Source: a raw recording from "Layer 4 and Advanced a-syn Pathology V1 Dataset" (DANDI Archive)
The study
Alpha-synuclein preformed fibrils, which seed Lewy-like aggregates, were injected into mouse primary visual cortex (V1), and neuronal calcium was imaged there in vivo: in layer 4 at 3-6 months, and in Thy1-jRGECO1a mice at an advanced stage, 11-13 months.

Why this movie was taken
It is one of many recordings, from the advanced-stage set: a spontaneous activity run at 12 months in a live Thy1-jRGECO1a mouse. The file does not say whether this mouse received fibrils or was a control. Two-photon imaging shows jRGECO1a, a red calcium indicator in excitatory neurons that brightens when they fire; it does not label aggregates. Left: fluorescence, fixed contrast. Right: same field, dF/F above each pixel's 30th percentile in this clip, black 0% to white +28%; fine speckle is noise, embossed edges are tissue motion. The clip covers 59.6 s in 150 frames, about 0.4 s apart, each averaging 4 raw frames (1327-1926 of 3000, 10 Hz), so brief events are blurred. Frames were rigidly aligned (largest shift 1 px) and smoothed in time and space; bleaching was not corrected. Scale is not recorded; the picture may be rotated or mirrored. The excerpt was not chosen for its content and may be uneventful.

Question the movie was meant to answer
What spontaneous calcium activity, if any, occurs in this field of V1, where and when, and is any of it shared between cells?

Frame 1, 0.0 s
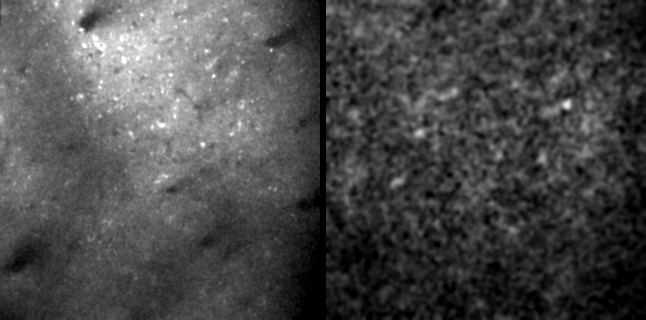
Excitatory neurons of a live mouse's visual cortex are being filmed among the processes that connect them. When a neuron fires, calcium enters through voltage-gated channels, binds jRGECO1a and brightens it; pumps and buffers then clear the calcium over hundreds of milliseconds, so each transient outlasts its spikes. A few small rings near the large vessel are probably cell bodies with indicator kept out of the nucleus. The many bright points could be dendrites or axons cut in cross-section, or indicator trapped in lysosomes, which is known for jRGECO1a; resting brightness therefore does not mean firing. Blood vessels carry no indicator and leave dark gaps, while the diffuse glow comes from unresolved neuropil.

The run asks which neurons fire without a stimulus and whether they fire together. In other work, alpha-synuclein aggregates impair synapses and alter cortical activity, but this animal's treatment is unknown and aggregates are unlabelled.

At the start the network is quiet to sparsely active. A few separate compact sites stand above baseline, and a thin, bent streak is probably a stretch of dendrite or axon carrying elevated calcium. Their coincidence in one frame does not show coupling, and the faint general elevation may partly reflect uncorrected bleaching.

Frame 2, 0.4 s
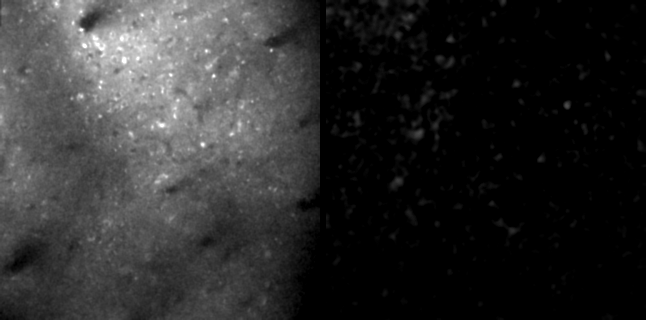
The local calcium signals outlast a sudden field-wide dimming, so these two changes probably have different causes. Neuropil and cells lose their general elevation together within about 0.4 s, and the loss seems deepest toward the margin where the raw fluorescence also darkens. Neuropil calcium could fall after a shared burst of firing, but such a broad, graded drop fits a small shift in focus as the brain moves, or a change in illumination, at least as well. I would not call it synchronized silence.

Several compact sites from the first frame, including the brightest, still stand above their surroundings, which favours real local signals over noise. Their calcium may be clearing, but the falling background exaggerates any decline. The bent process has almost faded into its surroundings. No new strong transient appears.

Correction: bleaching is too slow to explain most of the earlier general elevation, which vanished in one step.

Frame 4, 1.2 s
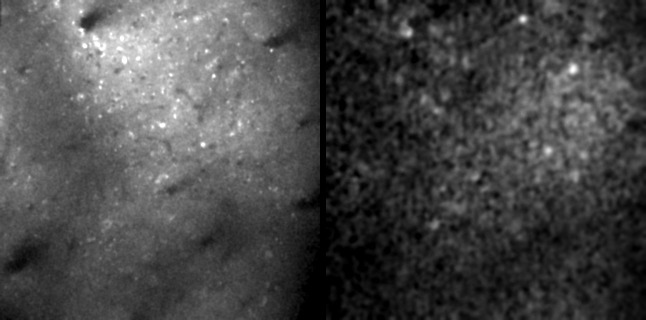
The local network probably enters a brief shared burst of activity. After a quiet spell in which the earlier compact sites fade, neuropil fluorescence rises across most of the field within about 0.4 s, most strongly in the upper right, where a faint rise came first. Neuropil pools calcium from many axons and dendrites, so a broad rise is expected when many inputs fire together.

Several separate compact sites stand out above this rise. The strongest began weakly one frame earlier, and at least two have no equally bright resting point beneath them, which favours calcium entry over trapped indicator. They are probably small cell bodies or dendrites cut across. One lies at the end of a faint line, possibly its process; another borders the large vessel, where motion could mimic a signal.

A focus or illumination shift could still contribute, but the regional focus and the new sites make shared activity more plausible than it was for the earlier dimming. One coincidence does not show connection.

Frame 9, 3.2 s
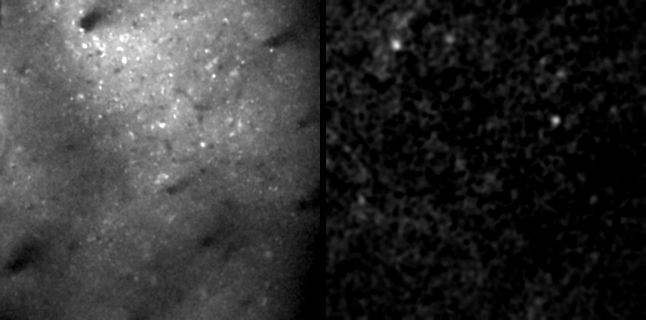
The network's shared burst crests about 0.4 s after the previous frame and then dissolves, leaving sparse local activity. Neuropil calcium peaks in the same upper-right region, and several compact sites brighten with it; most fade over the next 0.4-0.8 s, as expected when firing stops and pumps clear calcium. One site lags, brightest as its neighbours decline. The process ending in a compact site brightens and fades with that site, supporting one continuous neurite.

As the burst ebbs, another site in that region lights up, peaks near 2.8 s and is now fading. It is probably a small soma or neurite firing on its own schedule, so activity here is only partly shared.

The final field-wide darkening spares this site and resembles the earlier dimming, so a focus shift may add to calcium clearance. The site bordering the large vessel brightens at 1.6 s as a small ring against the vessel wall, about a quarter above its surroundings and without a comparable dark partner, so it is more probably a soma than displacement. A second site a little farther from the vessel lights up from 2.4 s and outlasts it.

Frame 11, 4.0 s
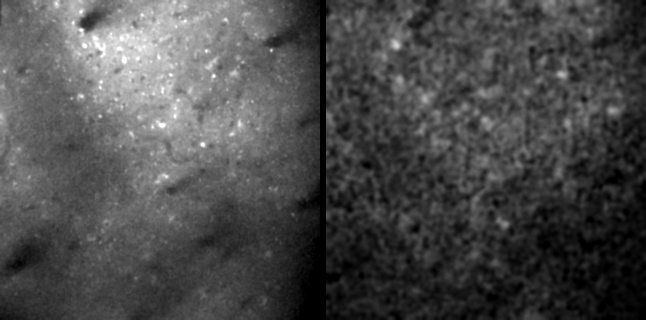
The network probably enters a second shared rise in activity, slower and more even than the first. Neuropil calcium climbs in two steps over about 0.8 s, mostly across the upper and central field, while the lower field and far right margin lag. Asynchronous firing of many axons and dendrites would produce such a gradual rise. Fine vessels keep their sharpness and structures barely move, so a focus shift is not needed to explain it, though a small one cannot be excluded.

Individual cells or neurites do not simply follow this rise. The independently timed site in the upper right returns to background within 0.4 s, consistent with a short burst followed by calcium clearance. The site near the large vessel weakens while the neuropil rises. Another in the upper right, already weakly active, strengthens, though a dark flank makes displacement possible. A site near the right margin brightens with the neuropil, and a fainter one appears late in the lower centre. Their staggered timing argues against one synchronous discharge.

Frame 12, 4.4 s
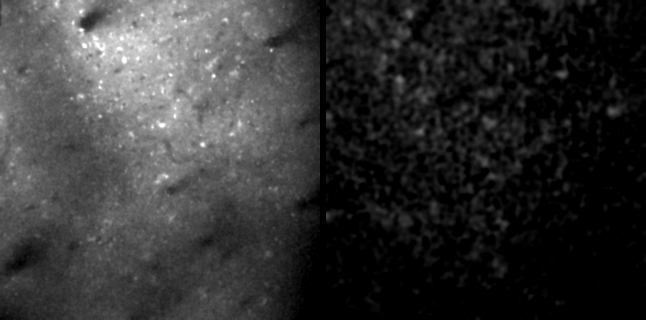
The neuropil loses its shared elevation within about 0.4 s, as it would if many axons and dendrites stopped firing together. In Thy1-jRGECO1a mice the signal halves in roughly 0.11-0.18 s after a response (PMC6181368), so calcium clearance is fast enough. Fluorescence falls by a similar 6-7% throughout the field, and the right and lower margins end darkest mainly because they had risen least. The bright stationary points, probably trapped indicator, keep their excess over their surroundings, whereas weaker illumination would have dimmed them too. A focus shift remains possible, although structures neither move nor blur appreciably.

A few neurons or neurites probably still carry elevated calcium. The compact site near the right margin stands out although its surroundings have gone dark, and the upper-right site and a central patch persist more weakly. The lower-centre site has nearly vanished, though calcium clearance and the falling background cannot be separated there. No strong new transient appears.

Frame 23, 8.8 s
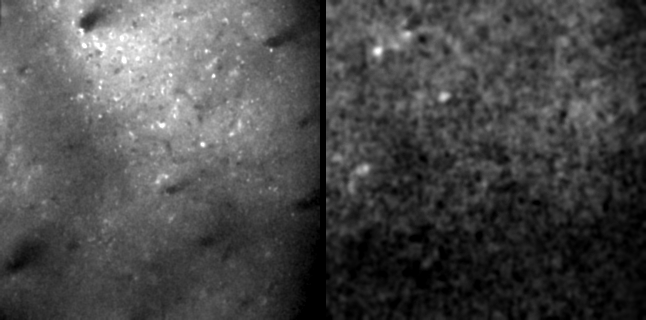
The cortex passes through a quiet phase and then a renewed rise. Neuropil reaches its lowest level at 4.8 s, 7-10% below its median, and stays low until about 6.4 s, except for a brief rebound in the upper field at 5.6 s, when several faint compact sites appear with it. Shared input could lapse and return in this way; in V1, stimulus-independent neuropil fluctuations are coherent over at least 200 µm (PMC5519560). At the lowest point the bright stationary points keep their excess, so weaker illumination, or absorption by dilated vessels, fits less well. Recovery begins on the left by 7.2 s while the centre and right stay dark, which tilt of the tissue could also produce.

By 8.8 s the neuropil is elevated again, mainly in the upper field, probably with renewed synaptic input, though a focus change could add.

A few neurons or neurites now probably fire. One site left of and below the large vessel strengthens from 8.0 s, while a ringed, probable soma in the upper centre and a paired patch at the left appear by 8.8 s. Their staggered onsets suggest overlapping activity rather than one synchronous discharge. The signal touching the large vessel sits on the same small ring as at 1.6 s, so renewed firing of that cell is likelier than displacement.

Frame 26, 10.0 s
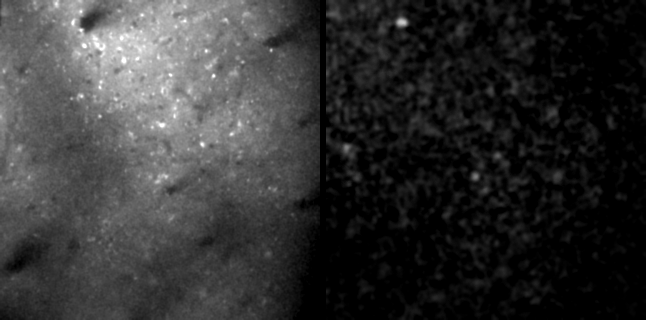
A few neurons or neurites hand activity on to a different set, while the neuropil swings as a whole. Neuropil fluorescence spreads across the field by 9.2 s, reaching the lower part, then collapses between 9.6 and 10.0 s by a similar 6-7% everywhere. Shared input that lapses would let calcium clear this quickly; a focus change could add, but so even a loss does not point to tilt.

The site left of the large vessel is fading by 9.2 s, and the ringed upper-centre site by 9.6 s, as calcium clearance after brief firing would predict. By 9.6 s several compact sites stand out together across the centre and right. Three remain weakly visible at 10.0 s despite the darkened neuropil, as does one near the left margin, favouring local calcium. Their overlap suggests partly shared activity, but a focus change could reveal several structures at once.

The brightest survivor borders the large vessel, where it brightens as a crescent in place with little darkening opposite, so a cell or process against the vessel wall fits better than displacement.

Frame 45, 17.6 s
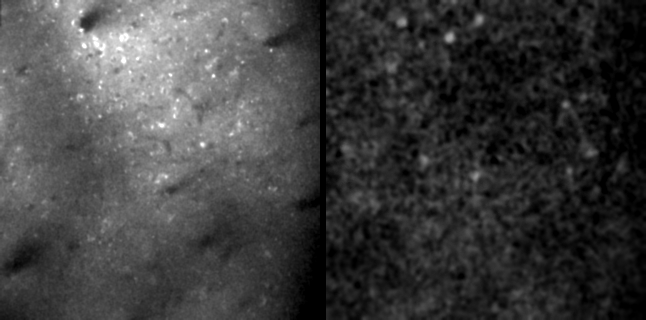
Two widely separated neurons or neurites brighten together and outlast the neuropil, which rises and falls twice. Neuropil is low from 10.4 to 12.0 s, elevated at 13.6-14.0 s, low again at 14.8-16.8 s apart from a partial recovery on the left at 15.6-16.0 s, and partly recovered by 17.6 s. With the earlier low the spacing is roughly 5 s, so slow shared synaptic activity is possible, but three lows do not establish a rhythm. One trough slightly spares the right and the next the left, by 1-2%, which could also come from tilt.

A compact site near the left margin and another in the upper right rise together from 14.0 s, peak at 14.4 s about 25% above their surroundings, and still stand out at 14.8 s when the neuropil has gone almost dark. That survival favours calcium in both, and common drive could recruit them, though one coincidence does not show connection.

A ringed, probable soma to the right of the large vessel is weakly elevated at 12.4 s and stronger at 17.6 s, with brighter raw fluorescence, favouring renewed firing. A left-central site also recurs then, as does the site beside the central bright cluster, from 17.2 s. A faint streak near the right margin could be a neurite or a motion edge.

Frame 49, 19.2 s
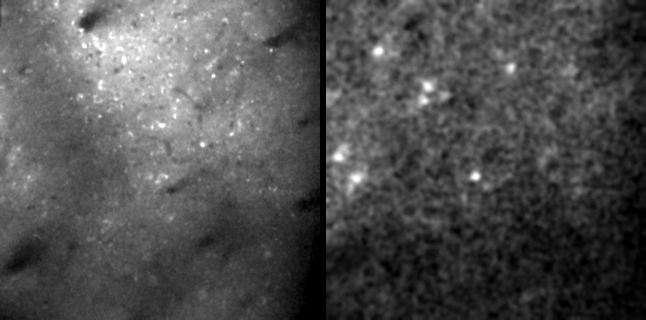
A set of separate neurons or neurites probably joins the most clearly shared local activity so far, with slightly staggered onsets. The three sites right of the large vessel fade by 18.4 s, while much of the upper-right neuropil dims. The site beside the central bright cluster then strengthens from 18.4 s, before the neuropil recovers and without a clear dark partner, which favours calcium. By 18.8 s a close pair below the large vessel, a site left of that vessel and one near the left margin have joined it. All brighten further at 19.2 s, when others appear in the upper centre and at the left margin.

Common synaptic drive could recruit these scattered sites, but the close pair may be parts of one cell. Upper-field neuropil also rises, while the lower field lags. Fine vessels keep their sharpness and position through this rise, so a focus shift is not needed to explain the sites appearing together, although a small one cannot be excluded.

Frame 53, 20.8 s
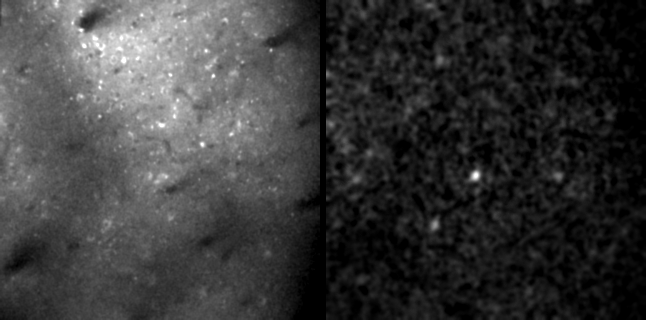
The probable neurons or neurites fire in overlapping turns rather than as one volley, while one sustains its calcium longest. The site beside the central bright cluster stays bright from 19.6 to 20.4 s and only weakens by 20.8 s, after the neuropil has darkened. Elevated for about 2.4 s in all, it probably fired repeatedly, since one brief burst should clear sooner. Its survival through the dimming strengthens the case for real calcium.

The close pair below the large vessel fades together by 19.6 s, as parts of one cell could, while their neighbour peaks just then. The left-margin sites also crest at 19.6 s. Several weaker upper-field sites join at 20.0 s and fade over the next 0.4-0.8 s. Common drive could recruit such staggered groups, but neuropil peaks and collapses alongside them, so focus remains a confound. The streak at 19.6 s follows a small vessel's edge, suggesting displacement.

By 20.8 s a faint lower-central site appears and one farther right persists; both are tentative.

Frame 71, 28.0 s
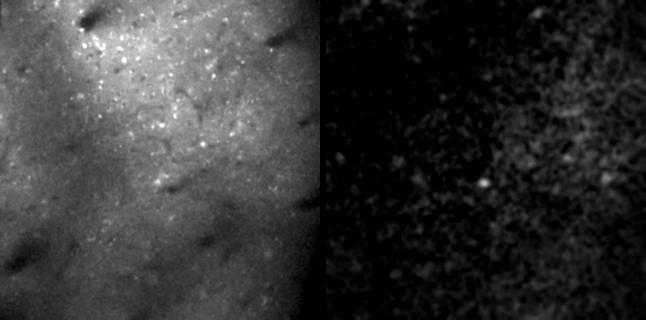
The site beside the central bright cluster probably fires in two separate bouts, and other cells take turns around it. Its first bout is almost gone at 21.6 s; a second rises from 22.0 s, peaks at 22.8 s and lasts to about 24.4 s, although the neuropil stays low at 22.0-23.2 s. A fall and renewed rise in one place favour repeated firing over slow focus drift. From 26.0 to 28.0 s a different bright structure in the same cluster lights up. Separate neurons or neurites may be firing in turn, but this spot borders a small vessel, where displacement is harder to exclude.

Two probable somata just below the large vessel give the clearest joint event, 17-25% above their surroundings at 23.6-24.0 s. One is the small ring against the vessel wall; the other is a dim round body nearby. The right and lower neuropil are still dark and neither has a strong dark partner, which favours calcium entry in both.

A lower-central site and one near the left margin peak at 21.2 s as the first bout ends. An upper-right site is elevated from about 24.4 to 26.4 s, and several centre-right sites stand out together at 26.8 s against dark neuropil, favouring local, partly shared calcium. The neuropil recovers first on the left, later on the right, which suits tilt or regional input.

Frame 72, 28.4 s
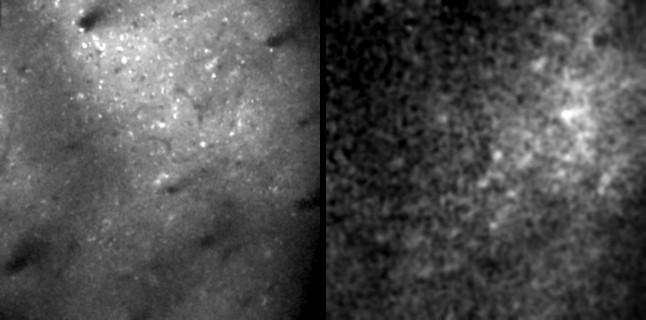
A patch of upper-right cortex probably enters a strong, local burst of shared activity. Within about 0.4 s the neuropil brightens steeply around a compact core and more weakly below it, while the far left stays low. A faint streak already lay at the core at 28.0 s, so calcium may have begun rising there first. Short bright extensions from the core could be dendrites or axons of one active cell, or simply dense neuropil receiving common input. The raw fluorescence brightens there too, in the same region that led the burst at 1.2-1.6 s.

Several compact sites join, including one toward the top of this patch and one just above the central cluster, as common drive could produce. The site in that cluster instead weakens while its surroundings rise, so its calcium is probably clearing independently.

Simple tilt would not readily place the peak inside the field, which makes calcium more plausible here than in the broader swings. Fine vessels and bright points stay nearly as sharp and in place, so a focus shift is at most a minor contributor.

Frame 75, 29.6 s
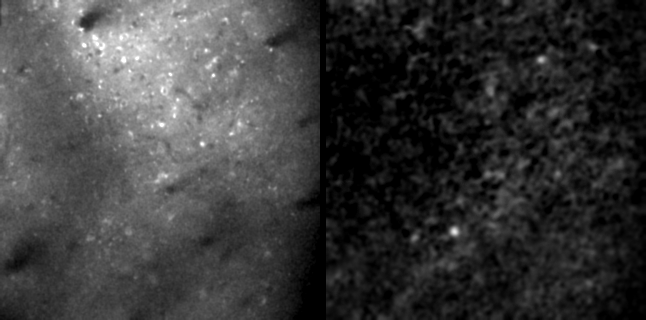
The upper-right burst crests at 28.8 s and then collapses within about 0.8 s, leaving a few neurons or neurites active. At the crest its core widens into two lobes, so more than one cell or branch may be involved, while neuropil rises more broadly and several compact sites strengthen with it, as shared drive could produce. The core loses most of its excess by 29.2 s, compatible with a brief burst followed by calcium clearance. Neuropil then falls across the whole field without fine vessels becoming noticeably sharper, so refocusing need not be invoked.

Two sites below the central cluster lag: weak at the crest, they strengthen by 29.2 s as the core fades. One has nearly gone by 29.6 s, but the other stays bright and coincides with a small round body now clearer in raw fluorescence, probably a soma, either firing later or brought into focus. The upper-right site also outlasts the neuropil, shrinking in place. The signal beside the upper-right vessel has a dark partner, suggesting displacement.

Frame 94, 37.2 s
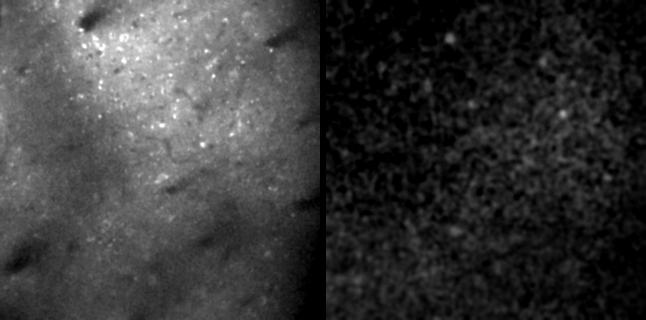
The strong upper-right burst does not recur at that strength; probable neurons or neurites instead brighten in small, changing groups. The round body below the central cluster weakens but stays elevated through 33.6 s, is lost by 34.8 s and faintly returns at 37.2 s. Four seconds of calcium suggests repeated firing, although slow focus drift could also hold it bright.

The ringed, probable soma in the upper centre fires again from 30.8 to about 32.4 s, beginning while the neuropil is dark. Neuropil rises from 31.2 s, peaks at 31.6 s, most in the upper right, and is already falling at 32.0 s with several sites in it, as common input could produce. At 34.8 s the clearest group lights against dark neuropil: the upper-right site again, a neighbour below it, and a compact site farther down with a short tail, probably a neurite. This favours partly shared calcium entry. The diffuse patch then beside the central small vessel may be local neuropil or displacement.

By 36.0 s one upper-centre site dominates, and by 37.2 s a ringed, probable soma right of the large vessel and a right-hand site replace it. Dim neuropil spares the lower field at 33.6 s but not at 34.8 s, which tilt or regional input could produce.

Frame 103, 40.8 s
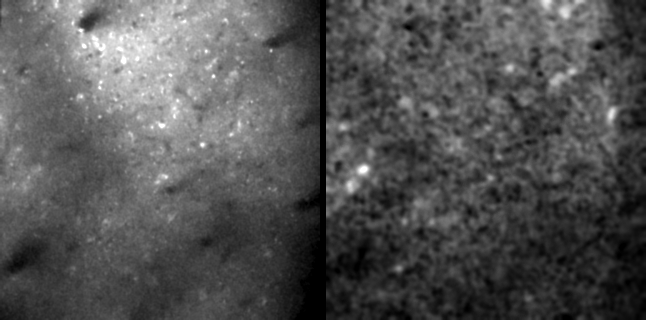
A few probable neurons or neurites keep firing on separate schedules, then the tissue probably shifts focus. The clearest site, just below and right of the large vessel, is bright at 37.6-38.4 s, weaker at 39.2 s and strong again at 39.6-40.0 s, then lost by 40.8 s. Two bouts in one place, while the neuropil dips near 38.8 s and then recovers, favour renewed spiking over displacement. The recurrent upper-right site is bright at 38.0-39.2 s. A top-field site brightens by 38.8 s, persists at 39.6 s and is fading by 40.0 s; the site beside the central cluster, active earlier, follows similar timing, so activity is partly shared. Upper-right neuropil rises with them, but only weakly and diffusely.

By 40.8 s the upper neuropil is broadly elevated, and a pair near the left margin, an elongated upper-right patch and top-edge sites stand out. Common input could recruit them, but the fine central vessel and many bright points have blurred, so another plane may have entered focus. The right-margin signal borders a vessel, suggesting displacement.

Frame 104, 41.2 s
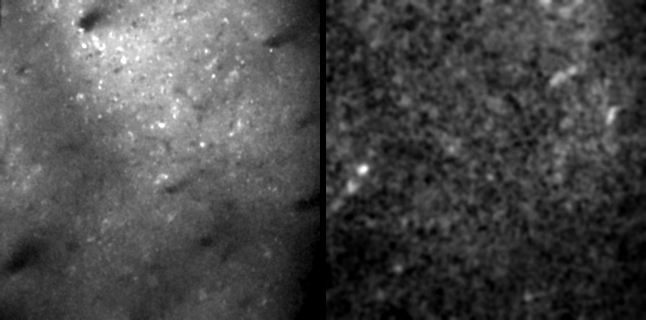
The pair near the left margin probably belongs to one neurite whose calcium stays high while the surrounding neuropil loses its elevation. Both spots hold nearly their full signal for 0.4 s, and a faint line now continues from them to the field's edge, as swellings along a dendrite or axon would look. Their shared timing would then reflect one cell rather than two coupled ones, although an obliquely running process brought into focus could look the same.

The elongated upper-right patch also persists and now reads as a short, bent streak, probably another stretch of neurite. The top-edge sites weaken, and the upper-centre site and a small left-margin site fade almost completely, as calcium clearance after brief firing would predict. Because the neuropil dims with them, most on the left, optics may exaggerate those losses.

The right-margin signal stays along its vessel, so displacement still fits. No strong new transient appears.

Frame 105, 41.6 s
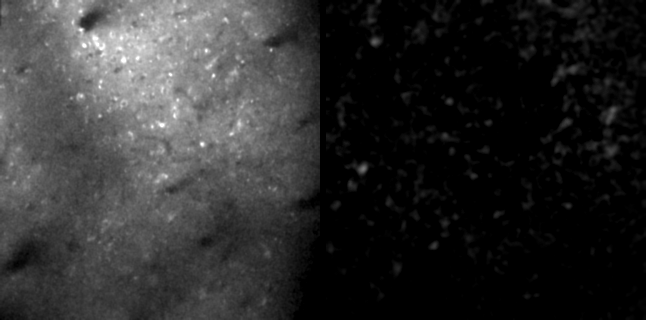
The tissue probably returns to its earlier focal plane, and the apparent calcium signals shrink with it. Neuropil loses its elevation almost everywhere within about 0.4 s, most completely in the lower field, while raw fluorescence darkens toward the right and lower margins and the fine central vessels sharpen again. Neurons falling silent would not sharpen vessels, although calcium clearance may add to the drop.

The left-margin pair fades together, leaving its upper spot clearest and the connecting line lost. The bent upper-right streak also dims but keeps its two-part shape. Shared fading fits one neurite clearing calcium, but its timing with the refocusing weakens my case for sustained firing: both processes may have been partly carried into view at 40.8 s. Their remnants still leave room for some real calcium.

A weak site left of the large vessel now stands out against dark neuropil, perhaps local firing, but it is too faint to call a transient. No shared burst is evident.

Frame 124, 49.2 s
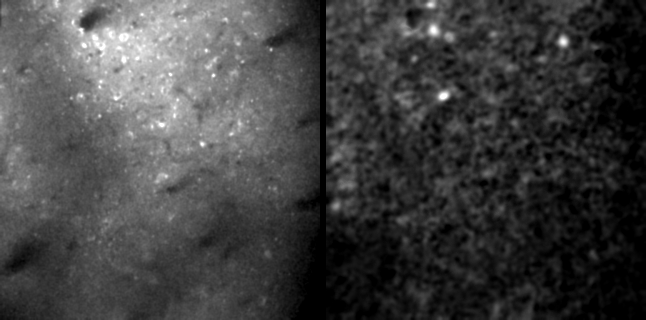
A few separate neurons or neurites become active in changing groups as the neuropil recovers. A right-central site lights at 42.4 s against dark neuropil. At 42.8 s neuropil is weakly elevated only in the upper right, and by 44.0 s only in the lower field. Shared input could move between regions, but this near-reversal suits tilt better.

The ringed, probable soma in the upper centre fires at 44.8 s, its fluorescence up by about a third, together with a site near the left margin that peaks at 45.2 s. Upper-left neuropil rises with them, so common input is plausible; the ring has nearly cleared by 45.6 s. By 46.8 s the clearest sites lie centre-right; by 48.0 s a strong site below the large vessel and a short chain that includes the site beside the central cluster replace them, while right-central neuropil rises. The chain could be one neurite.

At 49.2 s those have faded and three others dominate: the ringed soma again, elevated since 48.4 s, a site in the upper right, and another probable soma right of the large vessel. The upper-right one was already weak at 48.0 s, so onsets are staggered. The neighbouring vessel's dark patch leaves displacement possible for the soma beside it. The other two, high above their surroundings, are probably real calcium. Activity looks only partly shared.

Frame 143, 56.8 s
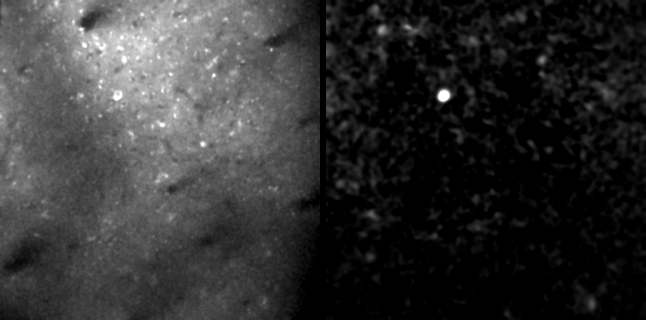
A single neuron to the lower right of the large vessel fires its strongest burst, the most convincing cellular transient so far. It is bright by 56.0 s, about 37% above baseline, and reaches roughly 70% by 56.8 s. Its raw fluorescence becomes a bright ring around a darker centre, as expected for a cell body with indicator kept out of the nucleus. The neuropil is falling as it brightens, neighbouring rings do not brighten comparably and no dark partner appears, so calcium entry fits better than focus or displacement. It is the same ringed soma that fired at 44.8 s and around 49 s. Upper-field neuropil and several sites had risen at 55.2-55.6 s, just before, so common drive may have started the burst even though the cell outlasts them.

Before it, the site beside the central bright cluster fires again from 50.0 to 52.0 s, peaking at 50.8 s about 37% above its surroundings and outlasting the neuropil. With its bouts at 18-24 s, this marks a recurrently active cell or neurite. Lower-right neuropil then rises by about 11% at 52.8-53.2 s with several sites toward the centre-right. Elevated neuropil switches from the upper left at 51.6 s to the lower right at 52.8 s, which suits tilt, although regional synaptic input remains possible.

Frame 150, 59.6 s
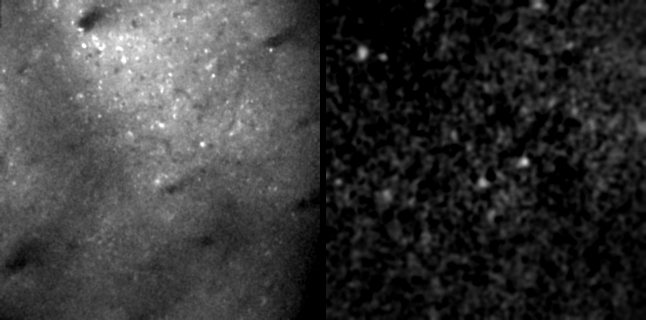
The neuron below and right of the large vessel crests as a regional rise in activity builds, then clears its calcium. Its ring peaks at 57.2 s, nearly 80% above baseline, stays bright at 57.6 s, and then loses about half its signal every 0.4 s, leaving only a weak remnant at 58.4 s. Pumps and buffers could clear it that fast once spiking stops.

Meanwhile upper-right neuropil brightens from 57.2 s, in the region that led earlier bursts, with several compact sites strongest at 57.6 s, as common input would produce. Most sites weaken by 58.4 s while the neuropil stays high and spreads toward the right margin. That may reflect continuing input from many unresolved axons, but tilt fits too. It collapses by 58.8-59.2 s. The neuron's burst preceded this rise but followed the one at 55.2-55.6 s, so its lead says little about who drives whom.

A pair near the left margin and one central site outlast the neuropil to the end, favouring local calcium. The site beside the lower-central vessel has a dark partner, suggesting displacement.

Overall, the clip supports sparse, partly shared activity; it cannot show whether alpha-synuclein altered it.

